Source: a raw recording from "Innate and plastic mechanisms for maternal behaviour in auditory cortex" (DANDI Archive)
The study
Virgin female mice can learn to retrieve isolated pups while co-housed with a mother and litter. The authors imaged auditory cortex neurons in vivo during tones, recorded pup distress calls and tempo-morphed calls, to ask how much call sensitivity is innate and how experience and oxytocin shape it.

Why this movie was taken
It is one of many recordings made to compare sound responses across animals, sounds and co-housing stages; it was not chosen for what it shows. This virgin was co-housed while slowed pup calls were played and imaged 24 h after first retrieving pups. Two-photon imaging of a calcium indicator (not named) in excitatory neurons; a cell brightens as calcium rises with firing. One grey panel. Prototypical calls (most common interval between syllables) and a non-prototypical call were played (the session name suggests j8a and j6b, and j1a), but sound times are not stored, so no change can be tied to a particular call. The clip covers 59.14 s, 232 frames about 0.26 s apart, from raw frames 82-315 of 1220. Running mean of 3 frames (0.8 s), slight smoothing, fixed contrast, gamma 0.7; no motion or bleaching correction. Scale not recorded.

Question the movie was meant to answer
Do excitatory cells in this field change brightness while prototypical and non-prototypical calls are played, and if so which cells, when and for how long?

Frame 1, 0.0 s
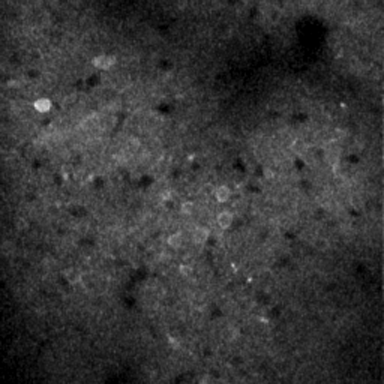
This is a patch of auditory cortex in a living virgin female, where excitatory neurons receive sound-driven input from thalamus and from one another. When such a neuron fires, voltage-gated channels admit calcium, the indicator binds it and the cell brightens; the signal then decays more slowly than the spikes, so brightness is a smoothed report of firing. In other cortical recordings only a sparse subset of cells, typically under 5% at any instant, responds strongly to a sound [PMC2214813]. The recording asks whether these cells respond to calls with common or unusual syllable intervals, a day after this animal first retrieved pups.

At the start most somata are close to resting calcium. A central cluster of neurons shows as faint rings, because the indicator fills the cytoplasm but is largely excluded from the nucleus. The haze around them is neuropil, the mesh of dendrites and axons, and the small bright spots and short streaks are probably neurites crossing the plane. Dark gaps may be vessels, unlabelled cells, or the indicator-poor nuclei of quiet labelled neurons, and the broad dark zone is probably the shadow of a surface vessel. One compact soma is bright throughout, nucleus included; it may be firing, but heavy indicator expression or poor health is as likely, and only a change over time could separate these.

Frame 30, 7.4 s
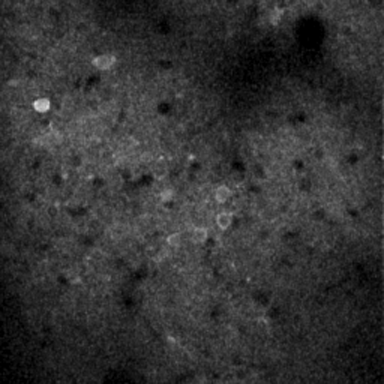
Two neurons at opposite edges of the field fire in turn, and two cells of the central cluster join weakly, while most neighbours stay near resting calcium. The cell at the lower edge is bright by 1.3 s and has faded by 3.6 s. The one beside the vessel shadow is invisible at 1.3 s, peaks with a process at about 2.6 s, is faint by 4.9 s and rises weakly again near 6.9 s. Between these, a soma at the cluster's lower end goes from faint to clearly bright at about 2.0 s, and the upper ring cell strengthens slightly, mainly at its rim, near 2.3 s. A rise within about a second followed by a slower fade fits a burst of spikes that opens calcium channels, after which pumps clear the calcium. Their staggered timing argues against tissue movement as the only cause, but any of them could be call-driven or spontaneous.

Small neurites near the compact bright soma flash at 1.3 s and dim by 2.6 s, probably a brief local calcium rise. That soma itself brightens from 3.6 s to a peak at 4.6–4.9 s, rim and nucleus together, then falls back. Most of this rise comes before a small tissue shift at about 5.1–5.6 s, so it is probably firing on top of a high baseline.

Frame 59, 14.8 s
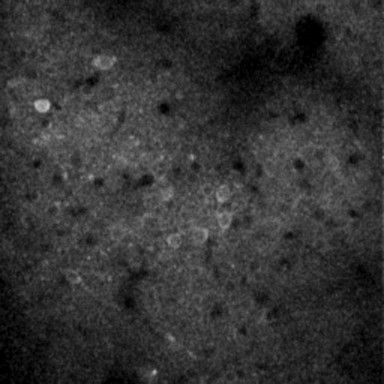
Activity in this interval is brief and mostly in the lower part of the field, in neurites more than in somata. Near the lower edge, a small compact structure is dark at 8.7 s, bright from 10.0 to 11.3 s, and then decays, leaving a faint remnant from about 12.3 s. This fast rise and slower decay fits a spike burst followed by calcium clearance. It lies well to one side of the soma that fired at the lower edge at 1.3 s, which stays at rest, so it is a different cell or neurite.

The nearby streak, probably a dendrite, also strengthens around 10.0–11.3 s and then dims. Spots just below the central cluster flash first, at 10.0–10.2 s. A diagonal row of spots below and beside the cluster then brightens in step, with a process next to the second ring cell, peaking at 10.5–10.8 s and fading by about 12 s. Their alignment and shared time course suggest one beaded neurite carrying calcium along its length; the row was also bright at the very start, so it probably fires repeatedly.

The central ring cells change mainly in outline, and the upper ring's nucleus fills briefly near 8.2 s just as the tissue shifts, which fits a slight focus change better than firing. The compact bright soma stays high with only small fluctuations, so its high baseline remains unexplained.

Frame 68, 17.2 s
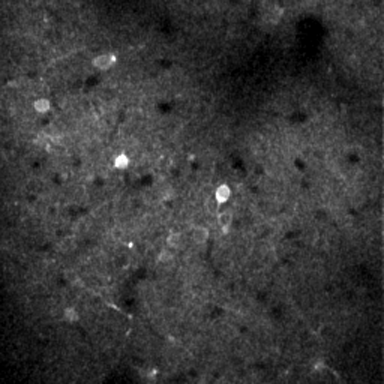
Several scattered neurons fire within about 1.5 s, the strongest activity so far, while most of their neighbours stay near resting calcium. The upper ring cell of the central cluster is faint at 15.6 s, a bright ring at 15.9 s and brightest at 16.4 s, then partly fades, its nucleus again dimmer than the rim. Its descending process lights too, probably a dendrite carrying calcium from a strong spike burst. A cell near the vessel shadow and one at the cluster's lower end also peak around 16.4 s.

A second group follows: a round soma left of the cluster, undetectable at 16.4 s, is bright by 16.9 s and still bright at 17.2 s, while neurites at lower left and a cell at lower right brighten.

Fixed-position somata brightening beside unchanged neighbours is hard to explain by focus shift. The clustering in time suggests shared input, perhaps a call, but spontaneous network activity could do the same. The two groups could reflect successive syllables, different response delays or chance.

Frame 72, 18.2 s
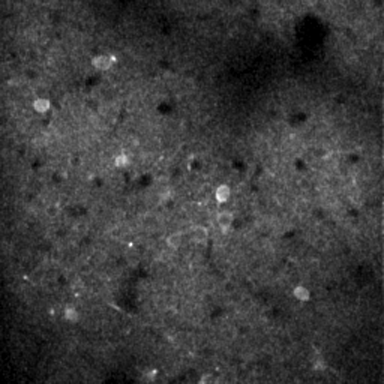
The burst is winding down in the neurons that fired first, while two others join late. The round soma left of the central cluster, intensely bright at 17.2 s, fades steadily to a patchy glow by 18.2 s, as expected once spiking stops and pumps and buffers clear calcium. The upper ring cell falls more slowly and stays well above its earlier baseline, so it probably took up more calcium or kept firing a little. A lower-left soma, just emerging at 17.2 s, peaks at 17.7 s and is already declining by 18.2 s, as are the dendrite-like streak beside it, a compact spot left of and below the cluster, and the lower-right cell. Their shared rise and fall suggests common input or parts of connected cells.

Against this decline, a soma right of and below the cluster, undetectable at 17.7 s, appears faintly at 17.9 s and clearly at 18.2 s, while its immediate surroundings barely change. The smoothing spreads its onset, so the true rise may be sharper.

Recruitment now spans over 2 s. Successive syllables of a call could drive different cells in turn, but spontaneous firing remains possible.

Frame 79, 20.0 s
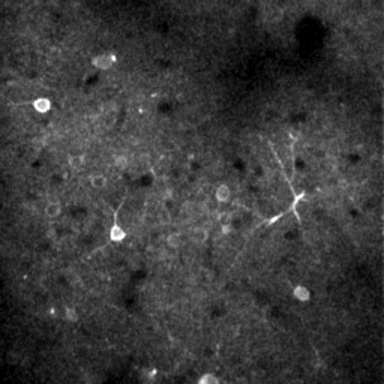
A second wave of firing recruits a largely different set of neurons while the first group clears its calcium. Left of the central cluster, a triangular soma undetectable at 18.9 s appears by 19.5 s and is intense by 20.0 s. Its forked process suggests a pyramidal neuron, with back-propagating spikes probably carrying calcium entry into its dendrites. A branching arbor to the right brightens in parallel; its soma is probably out of plane. Such simultaneous onsets suggest shared drive, though no call can be assigned. The soma right of and below the cluster reaches a bright plateau from 18.4 s, and the lower-edge soma brightens over the same period.

The upper-left compact soma, the persistently bright one, jumps between 19.7 and 20.0 s, its rim exceeding its nucleus as a process lights. This second and larger rise after 4.9 s shows it can fire, which weakens the poor-health explanation without explaining its baseline.

Some dark gaps are the nuclei of labelled neurons: one acquires a faint rim that peaks at 18.9 s, and two others do so by about 20.0 s. These otherwise invisible cells probably fired weakly.

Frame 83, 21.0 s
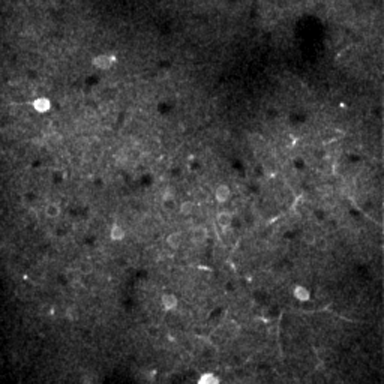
Firing passes to a third set of neurites and cells as the second wave clears its calcium. The triangular neuron is still intense at 20.2 s but much dimmer by 20.7 s. Its forked process falls somewhat sooner, to less than half its peak by 20.5 s and a fifth by 21.0 s, when the soma still holds over a third; thin dendrites probably clear calcium faster because they have more membrane per volume. The arbor to the right also loses its fine branches first.

Meanwhile a soma below the central cluster, which had flickered at 18.9 s and gone dark, emerges again at 20.5 s and is distinct by 21.0 s. The lower-edge soma strengthens, and branching neurites at lower right light from about 20.7 s, as does a short segment beneath the cluster. The diagonal row of spots that flashed at 10.5–10.8 s lights again with them. These neurites probably carry spike-evoked calcium from neurons outside the plane.

So many thin structures changing together could partly reflect a focus shift, but the upper ring cell and the outlines of other quiet cells stay steady, so firing is likelier. The persistently bright upper-left soma remains high, its nucleus now nearly matching its rim, probably as calcium spreads inward, though it is close to the display limit. Recruitment now spans about 5 s, compatible with repeated syllables or ongoing spontaneous activity.

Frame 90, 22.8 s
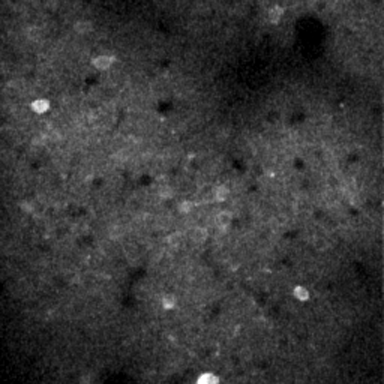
The third wave ends mainly through calcium clearance, while a few cells fire briefly. The arbor to the right and the triangular soma fade frame by frame from about 20.5 s, and the spots and branches at lower right from about 21.2 s; all are near baseline by 22.3 s. A quiet ring cell at left loses its rim by 21.5 s. These smooth declines, starting at different times, fit clearance after firing and support reading the neurite wave at 21.0 s as activity. The tissue shifts slightly at 22.3–22.5 s and some nuclei change shape then, so a small depth change may add to the losses, but most of the fading comes before it.

Some activity continues. A soma near the left edge, with a descending process, is absent at 21.5 s, clear at 22.0–22.3 s and fading by 22.8 s. Its rise begins before the shift, so a brief burst is likely. The long dendrite-like process on the right stays bright to about 22.5 s, and a cell beside the vessel shadow emerges from 21.5 s and persists. The soma below the cluster re-brightens at 22.5 s, but that coincides with the shift.

The lower-edge and lower-right somata remain bright, suggesting high calcium or strong indicator expression. The upper-left bright soma dims slightly and its process disappears.

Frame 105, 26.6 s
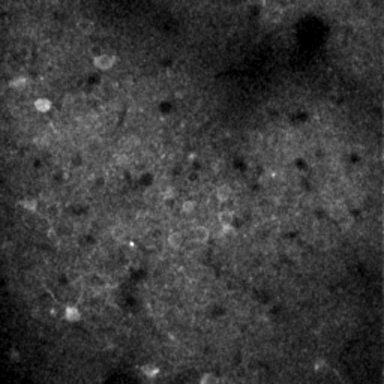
The network goes quiet as earlier responders clear their calcium, then a group of neurons fires together. The soma below the central cluster is nearly gone by 24.1 s, the lower-right soma is lost by 25.3 s, and the lower-edge soma dims throughout. Because these cells fade at different rates while the ring cells remain visible, they were mostly in decaying transients, which makes the strong indicator expression I suggested at 22.8 s less likely.

During the lull, the diagonal row of spots at lower right lights again at 23.6–24.1 s, all in step as at 10.8 and 21.2 s, so it is probably one beaded neurite of a cell that fires repeatedly. A cell above the bright upper-left soma, with a process, peaks near 25.6–25.9 s.

Between 26.1 and 26.6 s, the lower-left soma lights with two dendrites, alongside a compact spot left of and below the cluster, a structure near the lower edge and the lower-right cell with its process. The same set brightened together near 17.5 s, so it behaves as a recurring group. The left-edge soma and its descending process return too, supporting a real burst there at 22.0 s. The central rings barely change, so shared input fits better than a focus shift, though a call cannot be separated from spontaneous activity.

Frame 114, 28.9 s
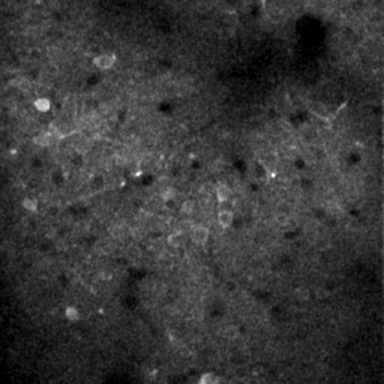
The group that fired together clears its calcium while the persistently bright upper-left neuron fires again, and from about 28.4 s a different set becomes active. The lower-left soma peaks near 27.0 s. Its left dendrite is lost by 27.4 s and the right one is nearly gone by 27.6 s, while the soma still holds half its peak at 28.9 s. This supports faster clearance in thin dendrites, since the two fade separately and the soma stays in view. The upper-left neuron rises by about half between 27.1 and 27.9 s, rim and nucleus together, then decays, a clear further transient. A compact spot right of the cluster, probably a neurite crossing the plane, peaks at about 27.6 s. Just after, the lower-edge and lower-right somata, bright together at 21–23 s, rise weakly together near 28.2 s.

By 28.7 s, two spots with a faint connecting process light left of the cluster, a forked neurite appears beside the vessel shadow, and processes brighten near a faint soma below the bright upper-left one. Shared input could drive them. The central rings change a little in outline around 28.2 s, but the quiet structure shows no general shift, so movement is unlikely to explain much. The small lower-edge structure fades steadily from 27.4 to 28.4 s, as clearance would produce.

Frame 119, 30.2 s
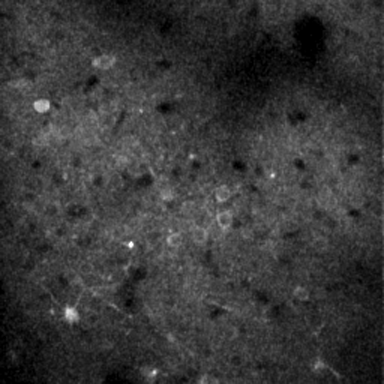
The lower-left neuron fires again, about three seconds after its last burst peaked, while the cells and processes active at 28.7 s go quiet. Its soma dims to 29.4 s, starts rising at 29.7 s and is intense by 30.2 s, when several dendrites are lit, probably by back-propagating spikes. The lower-right soma with a process and the compact spot left of and below the cluster rise in step, as they did near 17.5 and 26.5 s. A third repeat with the same partners makes chance overlap unlikely and points to shared input; successive calls or syllables could supply it, but recurrent spontaneous bursts would look the same.

The preceding losses are less certain. The two spots fade gradually from 28.9 s, as clearance would produce, but by about 29.7 s the forked neurite and left-edge soma have gone too, while the central rings blur and then re-form sharper by 30.0–30.2 s, so the tissue probably moved slightly in depth. The losses therefore mix clearance with movement, and the newly visible thin processes may owe something to the shifted plane. The lower-left soma, visible throughout, is the best evidence for real firing.

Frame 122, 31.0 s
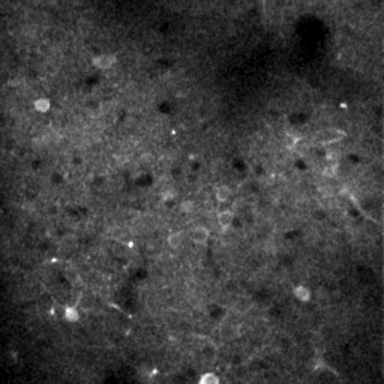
A further group of neurons joins the burst while the lower-left neuron stays high in calcium. Right of and below the central cluster, a soma that was a faint ring at 30.2 s brightens in every frame to 31.0 s. A lower-edge soma rises from barely visible to one of the brightest cells, its rim stronger than its nucleus, as expected while calcium is entering cytoplasm. The three-frame averaging could turn abrupt onsets into these ramps.

From 30.7 s, a forked neurite, a looped process and a long oblique dendrite-like process light on the right, probably carrying spike-evoked calcium from cells outside the plane. The central rings change somewhat in outline, so a small depth shift may help reveal these thin processes, but the two somata brighten progressively in place, which favours firing.

The lower-left soma remains intense as its left dendrite fades, again fitting faster dendritic clearance. Recruitment staggered over under a second could reflect shared call-driven input or spreading spontaneous activity.

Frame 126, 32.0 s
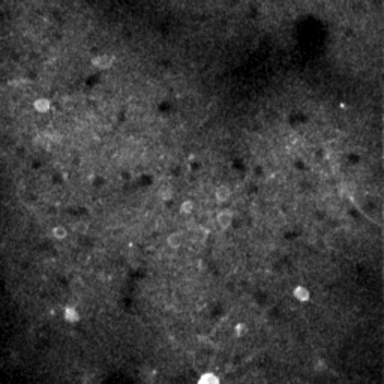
The burst spreads to more neurons while thin processes recruited first begin to clear calcium. The lower-edge soma keeps brightening and its nucleus nearly matches its rim by 32.0 s, probably as nuclear calcium catches up, though averaging light from above and below the nucleus and the display limit could add to this. A branched process rising from it, probably a dendrite, is clearest at about 31.5 s and fades while the soma stays bright. The lower-right soma also strengthens.

New cells join: a soma between these two emerges by 31.2–31.5 s, and a small cell left of the upper central rings brightens steadily to 32.0 s. A ring-shaped cell well above the lower-left neuron appears at 31.5 s and sharpens, its nucleus dark.

The lower-left soma dims only modestly as its remaining dendrite and the compact spot fade, again fitting faster clearance in thin structures. One central ring loses its closed outline over the same period, but quiet cells elsewhere keep their outlines and position, so a depth shift probably contributes little. Firing is the likelier explanation for the new ring, and sustained somatic brightening the strongest evidence of it.

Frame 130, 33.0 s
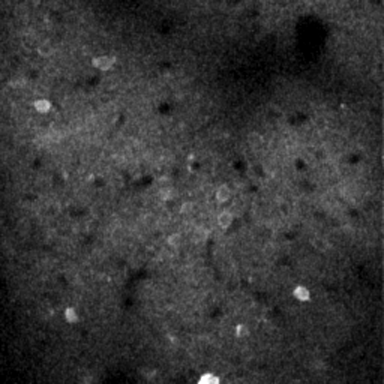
The burst stops recruiting neurons, and its members clear calcium at different rates. The ring-shaped cell above the lower-left neuron is faint by 32.3–32.5 s and gone by 32.8 s, under a second after its peak and far faster than the lower-left soma faded after its earlier burst. Over the same second the long oblique process on the right and a nearby bright spot fade, as does the compact spot below and left of the cluster. A central ring changes from angular to round, so a small depth change cannot be excluded, but quiet cells across the field keep their outlines and position. A brief, weak burst therefore explains the ring cell's appearance at least as well as movement.

The small cell left of the upper rings fades gradually through 33.0 s, as clearance would produce. The lower-edge and lower-right somata stay bright, so their calcium remains high through slow clearance or continued spiking. The lower-left soma holds to 32.3 s and then loses about a third by 33.0 s. Neither a call nor spontaneous activity can be assigned.

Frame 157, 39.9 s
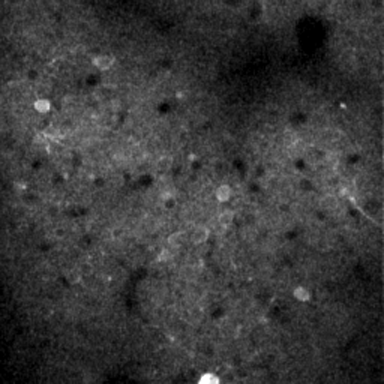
The upper ring cell of the central cluster fires two bursts in succession, about 18–19 s after its first, as the earlier group clears its calcium. Its rim rises from 33.5 s to a first peak at 34.1 s with the nucleus lagging, falls by half at 35.1 s, then climbs past the earlier level from 35.3 s; by 35.6–36.4 s the whole soma is at the display limit, so this burst is at least as strong as the one at 16.4 s. It then fades to a modest, nearly evenly filled disc at 39.9 s. The neighbouring rings barely change, so firing explains this far better than a depth shift.

Scattered spots around a dark gap left of the cluster are bright at 34.3 s and mostly gone by 35.3 s, probably varicosities of one or a few neurites. The diagonal beaded neurite below the cluster lights once more at 37.1–37.6 s. A triangular soma at the cluster's lower end peaks near 39.2 s, and the upper-left bright neuron rises by about half at 38.1–38.7 s.

The lower-left soma is lost by 36.4 s. The lower-right soma fades but returns at 36.6 and 39.7 s, and each time the lower-edge soma, which had dimmed to a third of its peak by 35.8 s, brightens with it. Such paired returns favour firing with shared input over movement. New neurites at 39.9 s suggest continuing activity, call-driven or spontaneous.

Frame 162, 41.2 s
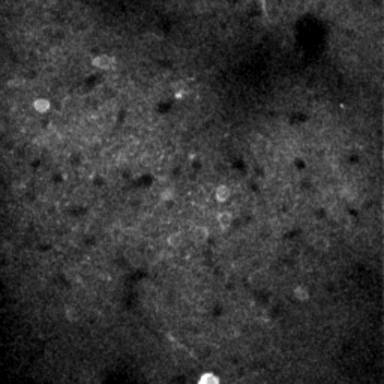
The neurites active at 39.9 s go quiet over one to two seconds, and few cells replace them. The arbor below the bright upper-left soma fades from 40.2 s and is lost by about 40.7 s. The long dendrite-like process on the right falls to about half by 41.0 s. Calcium clearance fits, as thin processes have also faded quickly before. The triangular soma at the cluster's lower end fades too.

The upper ring cell changes from an evenly filled disc to a rim with a darker nucleus by 41.2 s, as expected if nuclear calcium finally clears. The lower-right soma dims steadily after 40.5 s, losing about half by 41.2 s. The ring cell below the upper one sharpens slightly from 40.5 s, which is not secure evidence of firing, but the quiet structure as a whole holds still, so the losses are mainly clearance.

A compact spot near the vessel shadow, weakly active since about 39 s, brightens again from 40.5 s to a peak at 41.0 s, probably a neurite with a local calcium rise, while the lower-edge soma stays bright.

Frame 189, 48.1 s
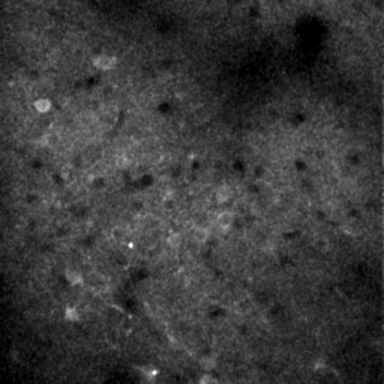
The field falls quiet as the last bright cells clear their calcium, then a sparse new round of firing begins. The lower-right soma and the spot near the vessel shadow are lost by 42.5 s. The lower-edge soma, bright since its return at 36.4 s, loses most of its signal over several seconds, consistent with spiking having stopped.

By 45.8 s a soma just above the lower-left neuron, undetectable at 44.5 s, is intense with a dark nucleus and a short process. It is a different cell from the ring that appeared farther above at 31.5 s. It peaks near 46.3 s, is still bright at 47.1 s and is a faint patch by 48.1 s, while the central rings barely change between 44.5 and 47.1 s, so firing is likely. The diagonal row of spots below the cluster, the same beaded neurite as before, flashes at 45.6–45.8 s and is mostly gone by 47.1 s.

At 48.1 s the lower-left soma, the compact spot, nearby neurites, a structure near the lower edge and the lower-right process light together. This is the fourth joint rise of the same set after 17.5, 26.5 and 30.2 s, which makes shared drive likely, call-evoked or spontaneous. The central rings blur slightly then, but a depth shift would not pick out these same structures each time.

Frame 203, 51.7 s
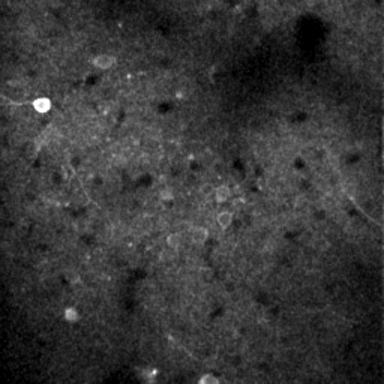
The persistently bright upper-left neuron fires its strongest burst so far, while the group active at 48.1 s goes quiet. Its soma is steady through 51.2 s, then by 51.7 s is intense, with the nucleus still dimmer than the rim and a process lit to its left, as expected while calcium is entering the cytoplasm. Nearby cells change far less and the tissue holds still, so movement cannot explain it. With earlier rises near 4.9, 20.5, 27.6 and 38.5 s, each followed by a return toward baseline, poor health is less likely still; strong indicator expression or steady firing could explain its baseline.

A thin neurite below it and the long dendrite-like process on the right light at the same time, suggesting shared drive, call-evoked or spontaneous. The central rings sharpen a little, but without a general shift, so firing is the likelier source of these processes.

Earlier, a lower-edge soma with an ascending process peaks near 49.4 s and is gone by 51.2 s, and a spot near the vessel shadow flashes at 49.9–50.4 s. The lower-left soma stays bright as its dendrites fade. The compact spot left of the cluster, its regular partner, holds to 51.2 s and then drops quickly as the soma also starts to fall, so clearance in a thin neurite explains the drop.

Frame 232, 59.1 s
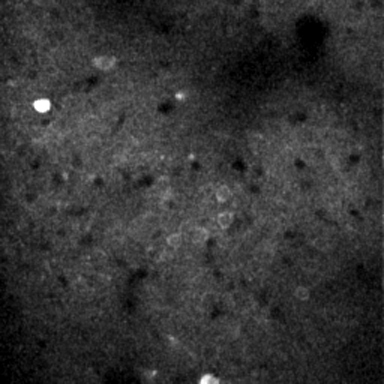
The bright upper-left neuron holds high calcium to the end of the clip, while firing around it stays sparse and brief. Its rim and nucleus both reach the display limit by 52.0–52.2 s and stay there, so neither their relative level nor slow decay against continued spiking can be read. Its process is strongest at 52.2–52.7 s and mostly gone by 53.5 s while the soma remains at the limit, which fits faster clearance in thin processes.

The lower-left soma clears by 54.3 s. The lower-edge soma brightens from about 53.3 s and stays bright, so it has probably fired again. A compact lower-right cell peaks at 55.3 s and the lower-right soma returns to a weak peak at 56.6 s; both were active with the lower-edge soma in the burst at 31–32 s, so these cells again share timing. The long right-hand process is visible again from 54.8 s, strengthens by 56.8 s and is mostly lost by 57.9 s. A ring cell beside the lower-right soma peaks near 57.1 s and then fades, while a spot beside the vessel shadow peaks near 58.4 s. The central rings change little, favouring firing over movement for the somata.

Excitatory cells here clearly change brightness, often repeatedly, but without sound times none can be called call-responsive.

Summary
In this auditory cortex field, excitatory neurons fire bursts, calcium enters through voltage-gated channels, and pumps and buffers then clear it, so indicator brightness gives a slow, smoothed report of spiking. Most cells stay near resting calcium while small groups become active, and several groups recur. After scattered transients up to 15 s, several neurons, including the upper ring cell of the central cluster, fire between 15.6 and 18.2 s. A largely different group follows at 20.0 s, including a triangular, probably pyramidal neuron with a lit forked process. The lower-left soma rises with the same partners (a compact spot, a structure near the lower edge and a lower-right process) near 17.5, 26.5, 30.2 and 48.1 s. The lower-right and lower-edge somata rise together near 18–21, 28, 31, 36.5 and 39.7 s, and again, more weakly in the lower-right one, near 55 s. The upper ring cell fires again at 34 and 35.6 s. A diagonal beaded neurite lights at the start and at 10.8, 21.2, 24.0, 37.5 and 45.7 s. The persistently bright upper-left neuron brightens near 4.9, 20.5, 27.6 and 38.5 s, then strongly at 51.7 s, and stays high to 59.1 s. Small tissue shifts, clearest near 8.3, 22.5 and 29.5–30 s, make some brief changes of thin processes uncertain, but the quiet structure is otherwise stable, including at 33 s, so firing and clearance explain most of what changes.

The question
The movie answers this partly. Excitatory cells do change brightness. The clearest cases are the upper ring cell (15.9–19 s and 33.5–39.9 s), the triangular neuron (19.5–22 s), the lower-left soma (17.2–18.7 s, 26.4–29.4 s, 29.7–36 s and 47.9–54 s) and the upper-left neuron (19.7–25 s and from 51.5 s). Neurite flashes often last one or two seconds and somatic transients a few seconds; the lower-edge soma is bright from 31 s until about 43 s only by rising again at 36.4 and 39.4 s. Many cells barely change. Because sound times are missing, the movie cannot show whether any change was evoked by a call, or compare prototypical with non-prototypical calls.

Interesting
1. The upper-left neuron has a high baseline and holds its last rise at the display limit for over 7 s. In two other clips of this field from the same animal it is again the brightest soma at rest and shows transients that return to baseline. Steady firing or strong indicator expression could explain the baseline; failing health looks unlikely. I am confident of the rises, not of their cause. Cell-attached recording with an expression reference would separate these.

2. The lower-left group rises together four times, and the lower-right and lower-edge somata about six times, far more consistently than shifted traces predict. In three episodes the lower-left group leads the other by up to about 1.5 s. The lower-left soma and lower-right process also rise together in both other clips; the second pairing is clear in only one. They could be ensembles sharing thalamic or recurrent input, and some members could be parts of one cell. I am fairly confident of the shared timing, not of its cause. Volumetric, motion-corrected imaging aligned to logged sounds and silent periods would test whether groups are call-locked or spontaneous.

3. Dendrites often dim before their somata, which fits fast clearance where surface is large for the volume; in neocortical neurons surface-to-volume ratio strongly affects decay [PMC2034355]. I am moderately confident. The nuclei of the upper-left neuron and the upper ring cell lag their rims by up to about half a second, but both cells soon reach the display limit. In cultured hippocampal neurons calcium crosses into the nucleus without measurable delay [PMC1950097], so the lag may reflect indicator exclusion instead. Nuclear calcium matters for activity-dependent transcription; fast line scans with nucleus-targeted and cytoplasmic indicators would test it.

